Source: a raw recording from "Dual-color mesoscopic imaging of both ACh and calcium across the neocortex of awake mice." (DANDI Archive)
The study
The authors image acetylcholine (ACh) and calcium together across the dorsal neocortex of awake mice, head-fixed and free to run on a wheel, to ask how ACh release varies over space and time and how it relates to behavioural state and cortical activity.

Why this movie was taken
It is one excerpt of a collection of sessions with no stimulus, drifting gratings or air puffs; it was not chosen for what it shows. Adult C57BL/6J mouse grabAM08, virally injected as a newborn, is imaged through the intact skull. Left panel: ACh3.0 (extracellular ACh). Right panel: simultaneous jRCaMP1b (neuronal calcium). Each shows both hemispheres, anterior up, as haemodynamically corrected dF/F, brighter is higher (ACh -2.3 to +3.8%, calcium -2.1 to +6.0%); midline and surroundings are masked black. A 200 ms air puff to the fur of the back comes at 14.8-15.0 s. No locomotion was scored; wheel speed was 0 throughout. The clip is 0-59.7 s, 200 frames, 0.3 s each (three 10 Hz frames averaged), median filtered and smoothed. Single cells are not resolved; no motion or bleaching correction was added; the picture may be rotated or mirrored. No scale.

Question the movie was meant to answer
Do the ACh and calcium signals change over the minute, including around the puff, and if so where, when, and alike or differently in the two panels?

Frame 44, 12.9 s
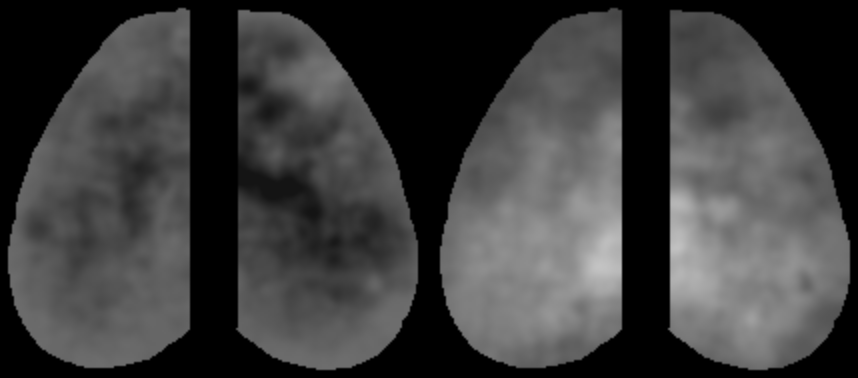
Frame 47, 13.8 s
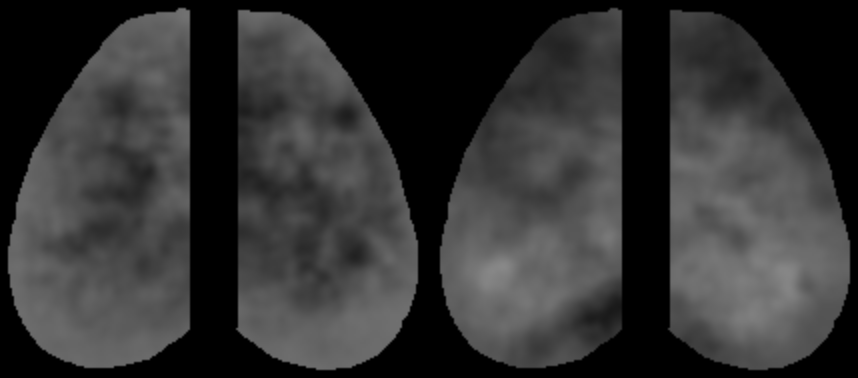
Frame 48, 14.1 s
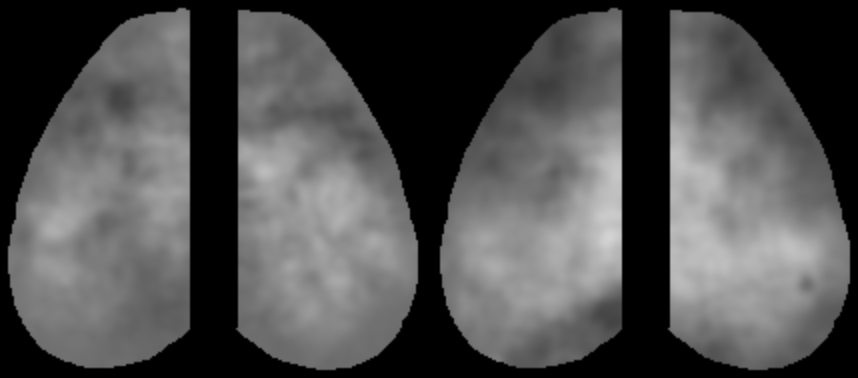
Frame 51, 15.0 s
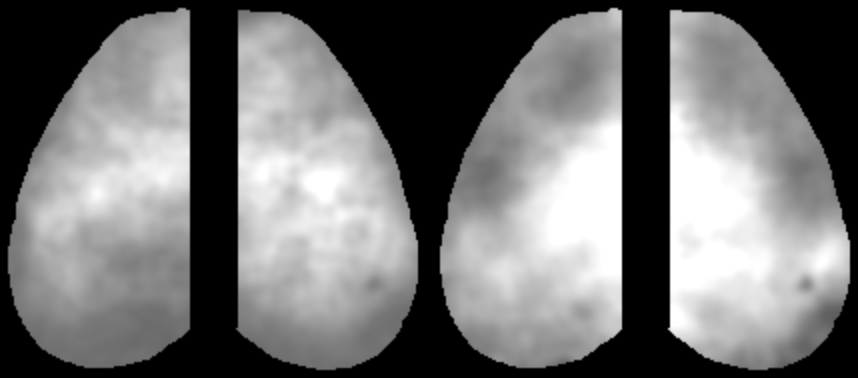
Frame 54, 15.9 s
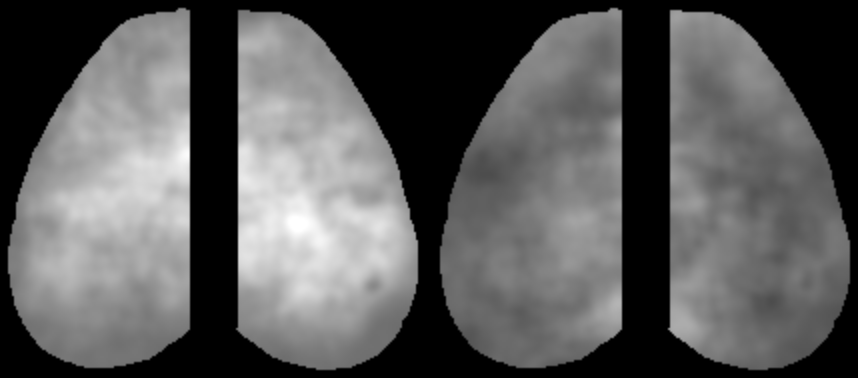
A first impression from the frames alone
Retrosplenial-centred calcium bouts occur while ACh is low, like cortical activity around hippocampal ripples. Seen: at 12.9 and 52.8 s calcium is strongest beside the posterior midline on both sides while ACh is at or near its lowest; about 1.2 s later ACh rises with a broader calcium bout (14.1 and 54.0 s). Midline bouts at 45.9-47.1 s also come with one-sided low ACh but no prompt surge, so the sequel is not fixed. Established: hippocampal sharp-wave ripples favour low cholinergic tone, and retrosplenial cortex is among the cortical areas coupled to them. Inference: these bouts may be the surface trace of offline hippocampal events in a still mouse. The movie contains no hippocampal signal.

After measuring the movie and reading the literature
Midline calcium bouts at low acetylcholine, one mouse
In two still recordings of one mouse, 11 of 17 bursts of calcium activity weighted to the back midline of the cortex came when acetylcholine was in its lowest third, against 1 of 23 in four other recordings, and nothing here shows that the hippocampus was involved.

No hippocampal signal, LFP, face motion or reference channel is available, so the ripple idea and the cortical state are untested. The one fair test in another still mouse, grabAM05, came out against a general rule: 0 of 7 bouts in the lowest third of ACh.

The bouts themselves are real. At 12.9, 46.5-47.1 and 52.8-53.4 s calcium beside the posterior midline rises to about 1.5-2.6% on both sides while ACh is low, at its minimum at 52.8 s. An isolated bout at 50.4 s was missed. The frame at 45.9 s is brightest in lateral somatosensory cortex, and 12.9 s is midline-dominated only relative to the whole cortex.

Midline cortex also leads during the puff and at 25.2 s, so a simple excess occurs at all ACh levels (mean percentile 0.50). Once its larger gain is removed, 4 of 6 bouts in this clip lie in the lowest ACh third (p 0.050; 5 of 8, p 0.083, by another definition; left hemisphere alone not significant). A grating clip of the same mouse, still with a very small pupil, gives 7 of 11 (p 0.011). The same mouse running gives 0 of 4, and grabAM07 0 of 5 and 1 of 7. Bouts in the main clip needed a small pupil as well as low ACh, though on few episodes. The midline is not unique: visual-weighted frames are also enriched at low ACh in the grating clip.

The suggested sequel fails. ACh rises follow midline bouts less often than other low-ACh frames (25% against 42%; 7% against 30%). The two surges look like separate arousals (inference).

The simplest explanation is a still, low-arousal animal whose cortex produces brief population bursts, some posterior-medial. Waking retrosplenial packets in synchronised epochs, with ripples tied to their onset, are described (PMC7181800). Ripples are therefore plausible companions, but around awake ripples retrosplenial voltage falls and calcium is mixed; strong activation comes from sleep or urethane. Movement, midline vascular residue and chance remain open. Averaging to 0.3 s may shape the apparent rhythm, and a one-minute excerpt holds few ACh cycles.

What is left as new is small: a link of midline-weighted calcium bouts to low cortical ACh, 11 of 17 bouts in two clips of one mouse. The record read does not mention it; the paper could not be opened. The archive allows a real test: gain-corrected retrosplenial parcel activity against ACh, pupil and face motion across all mice.

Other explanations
1. Surface trace of hippocampal ripples (reader's inference), about 12%. Untested. For: ripples are commoner in synchronised states and coupled to packet onset; septal cholinergic stimulation reduces them. Against: around awake ripples superficial agranular retrosplenial voltage falls, with mixed cell responses; strong retrosplenial activation was seen in sleep/urethane; the bouts are one of several patterns.
2. Microarousals or small movements, about 13%. For: lateral somatosensory/medial frontal spots at 45.9 s; bouts at 14.1 and 55.8 s come with ACh surges. Against: most low-ACh RSC bouts lack a prompt ACh rise; pupil shrank through 45-54 s. Face motion not available.
3. Haemodynamic or motion residue, including the midline sinus, about 8%. For: midline site; one-frame falls of 2.3-3.2%, no in vivo indicator decay figure obtained. Against: bilateral agreement, varied topography, positive fast Ca-ACh correlation.
4. Chance and choice of definition in one animal, about 12%. For: main-clip p values run from 0.03 to 0.23 for most cuts (0 of 180 only with the puff left out), and several definitions were tried. Against: rec_16120130 at p 0.011 or 0 of 180 shifts.
Processing: the maps are not projections. Averaging to 0.3 s could alias faster packets and make the 0.6 s spacing; smoothing spreads the medial signal; the one-minute excerpt holds few ACh cycles. None would itself place bouts at low ACh, but the excerpt could do so by chance.

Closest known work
Nearest opened: PMC7181800 (passages). Same: awake head-fixed mice, retrosplenial population packets in a synchronised state; ripples are fewer in desynchronised epochs and coupled to packet onset. Differs: probes with CA1, no ACh, no widefield. Left as new: only the measured link of posterior-medial calcium bouts to low cortical ACh, in one mouse.
PMC9876570 (opened, passages): awake widefield around ripples; retrosplenial voltage falls, glutamate rises, calcium mixed. No ACh.
PMC7096182 (opened, passages): sleep/urethane; retrosplenial most strongly ripple-modulated. No ACh.
PMC8064750 (opened, passages): septal cholinergic stimulation cuts ripple incidence. No cortical imaging.
PMC5105162 (abstract opening only): pupil tracks cortical cholinergic and adrenergic activity.
No paper with dual ACh/calcium widefield showing this was found; the search covers titles and abstracts only.

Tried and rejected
- Raw RSC-minus-neighbour difference: scales with overall amplitude and counts the puff; gave no link to low ACh.
- Linear correlation of the residual with ACh: -0.09 in main (p 0.47); rec_16120130 -0.26 (0 of 180) or -0.22 (p 0.09) by definition.
- ACh rise as the sequel of a bout: rejected.
- RSC as the only region tied to low ACh: not supported; visual residual equally enriched in rec_16120130.
- Generality across still mice: rejected for rec_16120106 (0 of 7).
- Inverse optical or correction coupling: not favoured.
- Low ACh alone as sufficient: not supported (0 of 16 frames with larger pupil, few episodes).
- Indicator decay check: no in vivo figure obtained.

